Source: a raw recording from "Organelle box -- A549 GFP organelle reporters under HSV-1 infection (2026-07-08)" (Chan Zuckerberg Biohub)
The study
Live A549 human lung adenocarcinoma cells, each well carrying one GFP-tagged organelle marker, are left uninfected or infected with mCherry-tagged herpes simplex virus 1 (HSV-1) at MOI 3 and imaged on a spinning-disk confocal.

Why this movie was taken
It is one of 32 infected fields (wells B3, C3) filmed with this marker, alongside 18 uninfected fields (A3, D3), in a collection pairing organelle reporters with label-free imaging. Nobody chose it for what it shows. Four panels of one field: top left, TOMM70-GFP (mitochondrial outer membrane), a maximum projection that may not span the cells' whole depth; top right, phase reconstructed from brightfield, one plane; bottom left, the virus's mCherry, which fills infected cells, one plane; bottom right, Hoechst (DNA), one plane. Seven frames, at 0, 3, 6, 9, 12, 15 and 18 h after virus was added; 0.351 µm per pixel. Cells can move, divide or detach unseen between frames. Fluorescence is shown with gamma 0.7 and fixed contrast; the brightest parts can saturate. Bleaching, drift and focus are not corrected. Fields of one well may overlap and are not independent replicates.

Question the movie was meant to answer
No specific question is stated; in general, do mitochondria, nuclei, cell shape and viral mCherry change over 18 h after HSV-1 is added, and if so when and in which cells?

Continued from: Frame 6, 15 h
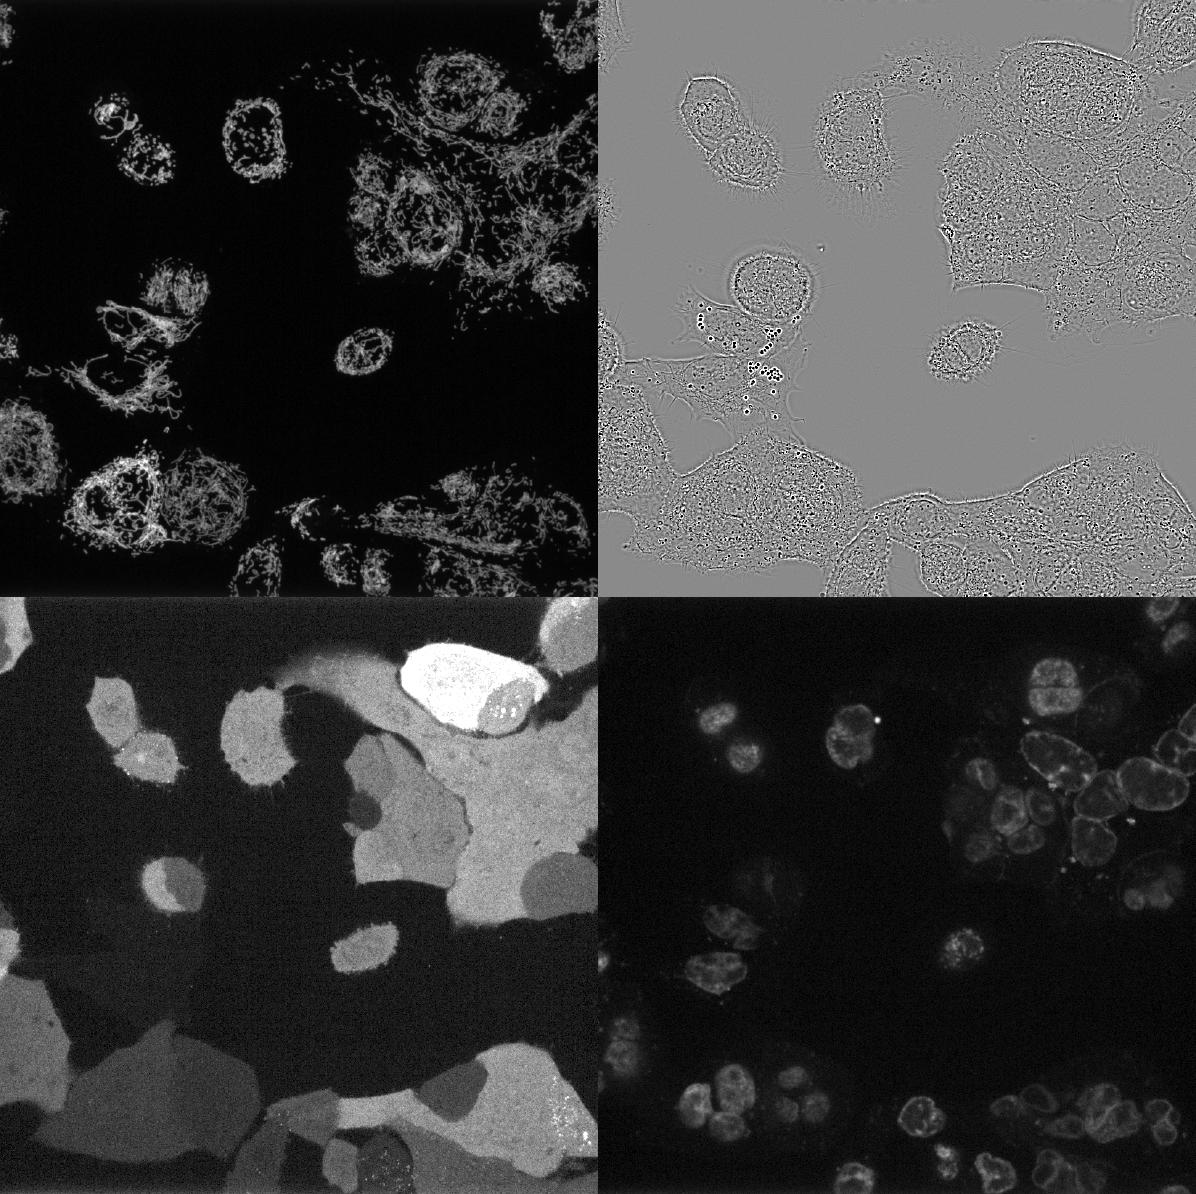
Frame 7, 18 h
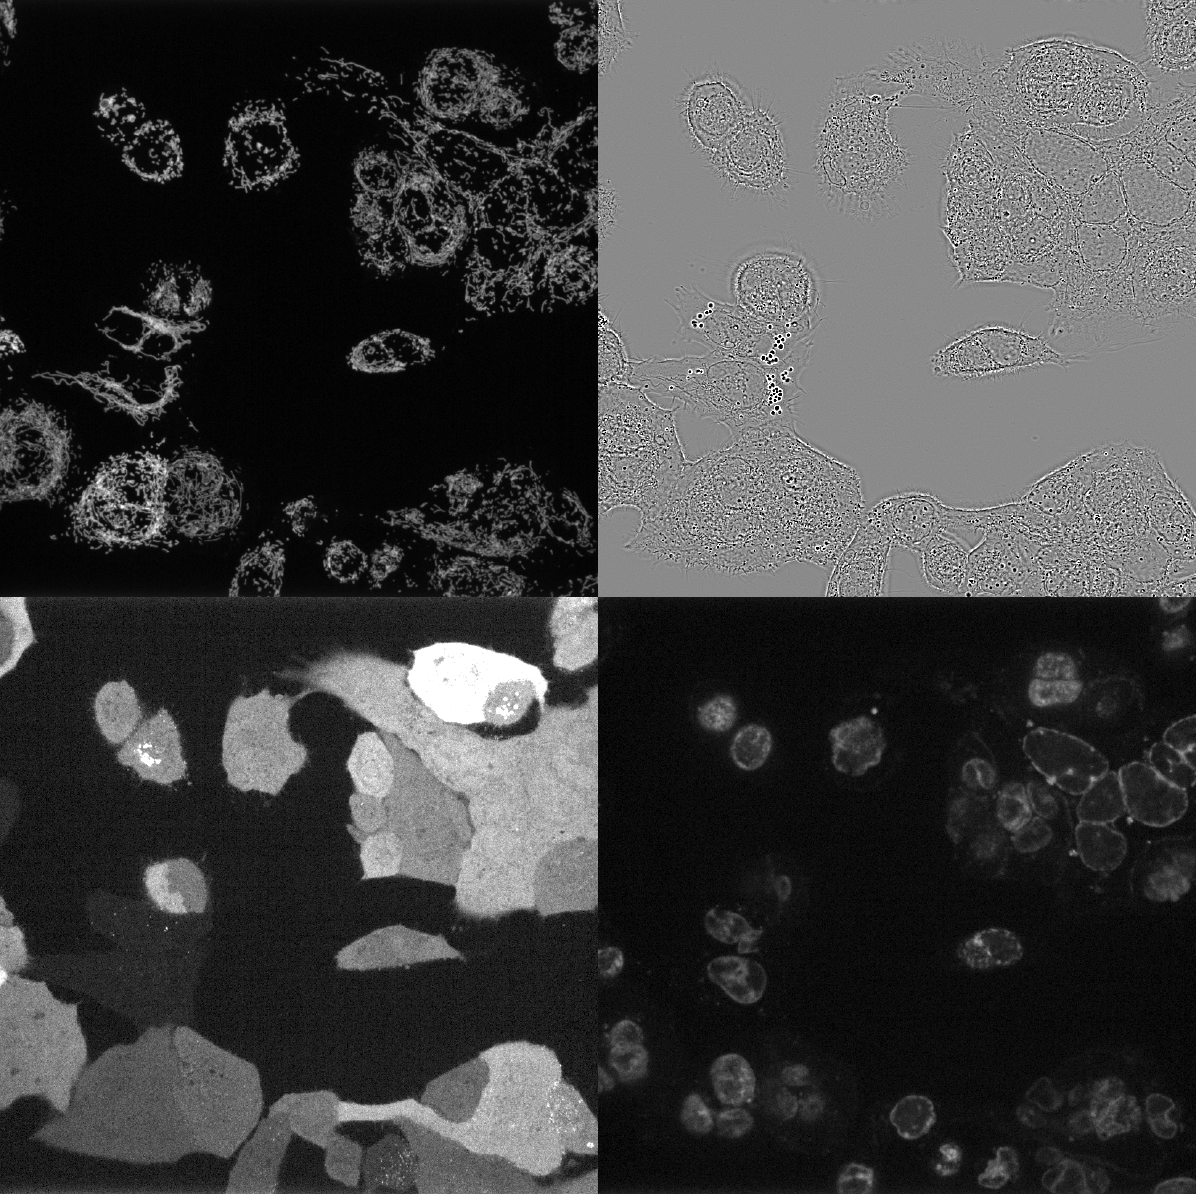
Infection is now reaching the last near-silent cells while the established syncytium matures. The two droplet-bearing cells have risen clearly above mCherry background yet keep long mitochondrial bundles, so reporter onset again precedes any network breakdown. Both sides of the lower-left border have brightened, the dim-TOMM70 side more, so that it now exceeds its neighbour; this supports separate expression behind intact membranes.

In the upper island's syncytium, nuclei are larger and emptier, with thin DNA rims, and mitochondria are confined to the spaces between them. Expanding replication compartments probably drive this.

At that island's free edge, all three small cells are now brighter than the neighbouring block, including the one that was nearly silent at 15 h. Expression can therefore climb very fast in a cell that has evidently not fused.

Nuclear change is not uniform. The cell just outside the island, whose nucleus had two large clear areas up to 12 h, now shows lumpy DNA throughout the section, and the brightest cell's two nuclei are filled with bright, coarse chromatin. A shift of the single focal plane may contribute.

The spindle-derived cell has spread and tapered again despite its mCherry, so its rounding was reversible rather than terminal. In the upper-left pair, the bright mCherry spot seen in one cell since 9 h, faint at 15 h, is now a larger cluster, possibly in endolysosomes, and that cell's nucleus shows a DNA rim.

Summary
HSV-1 turns on its genes unevenly across this A549 culture, and reporter brightness does not set how far each cell is remodelled. At 0 h threadlike mitochondria surround textured interphase nuclei. Two cells glow faintly at 3 h and lead at 6 h. By 6 h two positive nuclei have large Hoechst-poor areas with DNA at the rim, matching the chromatin margination that accompanies replication compartments in other work (PMC5378911). One level of mCherry already joins two upper-island cells at 6 h; by 15 h that territory has taken in the right-margin cell and holds a row of rimmed nuclei in a shared mitochondrial network, a probable syncytium driven by viral glycoproteins. By 18 h its nuclei are larger and emptier. In the lower-left island, a very bright and a dim TOMM70 cell merge between 9 and 12 h, but the merged territory stays sealed from the dim mass beside it. Other infected cells contract. Two droplet-bearing cells, apparently daughters of one division, become clearly positive only at 18 h. The spindle-derived cell, rounded by 6 h, tapers again at 18 h, so rounding was not terminal.

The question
Partly answered. mCherry starts at 3 h in two cells, rises in a subset by 6 h and by 18 h reaches nearly all visible cells; two uninfected fields stay at background. DNA margination is visible at 6 h, widespread in the upper island by 9 h and strongest in the probable syncytium at 15–18 h; no such large cleared nuclei were seen in the control nuclei examined at 9 and 18 h. Shape changes in both directions: merging in islands, and contraction in the upper-left pair and in the flat cell just outside the upper island. Control cells keep dividing and cover more substrate instead.

Mitochondria relocate and, in some cells, shorten, but threads persist through mCherry onset in many. Average TOMM70 brightness and traced thread length fall by 18 h, but both also fall in the two control fields, so imaging or culture time explains at least part of this and fragmentation is not established as a viral effect. Elsewhere HSV-1 has been reported to make mitochondria longer and perinuclear (PMC11045090). Hoechst dimming is likewise shared with controls. Three-hour gaps, single-plane nuclei and only two control fields limit this.

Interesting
1. Fusion looks selective and is not predicted by expression. The brightest territory stays sharply bounded beside the probable syncytium, although it may itself be two cells fused by 6 h, since one mCherry level covers two nuclei that had separate mitochondria at 3 h. The bright TOMM70 cell fused with one dim neighbour but not the other. Contact, receptor access or glycoprotein level may decide; fusion is also under viral genetic control, as gB-tail and gK mutants form large syncytia (PMC8472851), and this virus's strain is not stated. Confidence is moderate. Test it with mixed cytoplasmic dyes, photobleaching across borders and gB- or gH-deficient virus.

2. One rounded body may hold a cell inside a cell. Two neighbours draw together at 3 h; at 9 h an mCherry crescent wraps a dark oval within one outline; by 12 h the oval is positive but dimmer, and at 18 h still is. This could be engulfment, or simply overlapping cells. Confidence is low. Test it with z-stacks, membrane labelling and ROCK inhibition, and compare uninfected wells.

3. Bright mCherry puncta recur in some cells touching others of different brightness. Some are the dimmer partner, as beside the brightest cell and at the bottom of the lower-right island. Others were the brighter partner when puncta appeared, as in the upper-left pair and at the right end of the lower-right island at 9 and 12 h. Uptake from a brighter neighbour therefore cannot explain them all; the cells' own concentrated or degraded reporter may. Confidence is low. Test it with lysosomal and capsid labels, and by co-culturing infected cells with differently tagged uninfected ones.

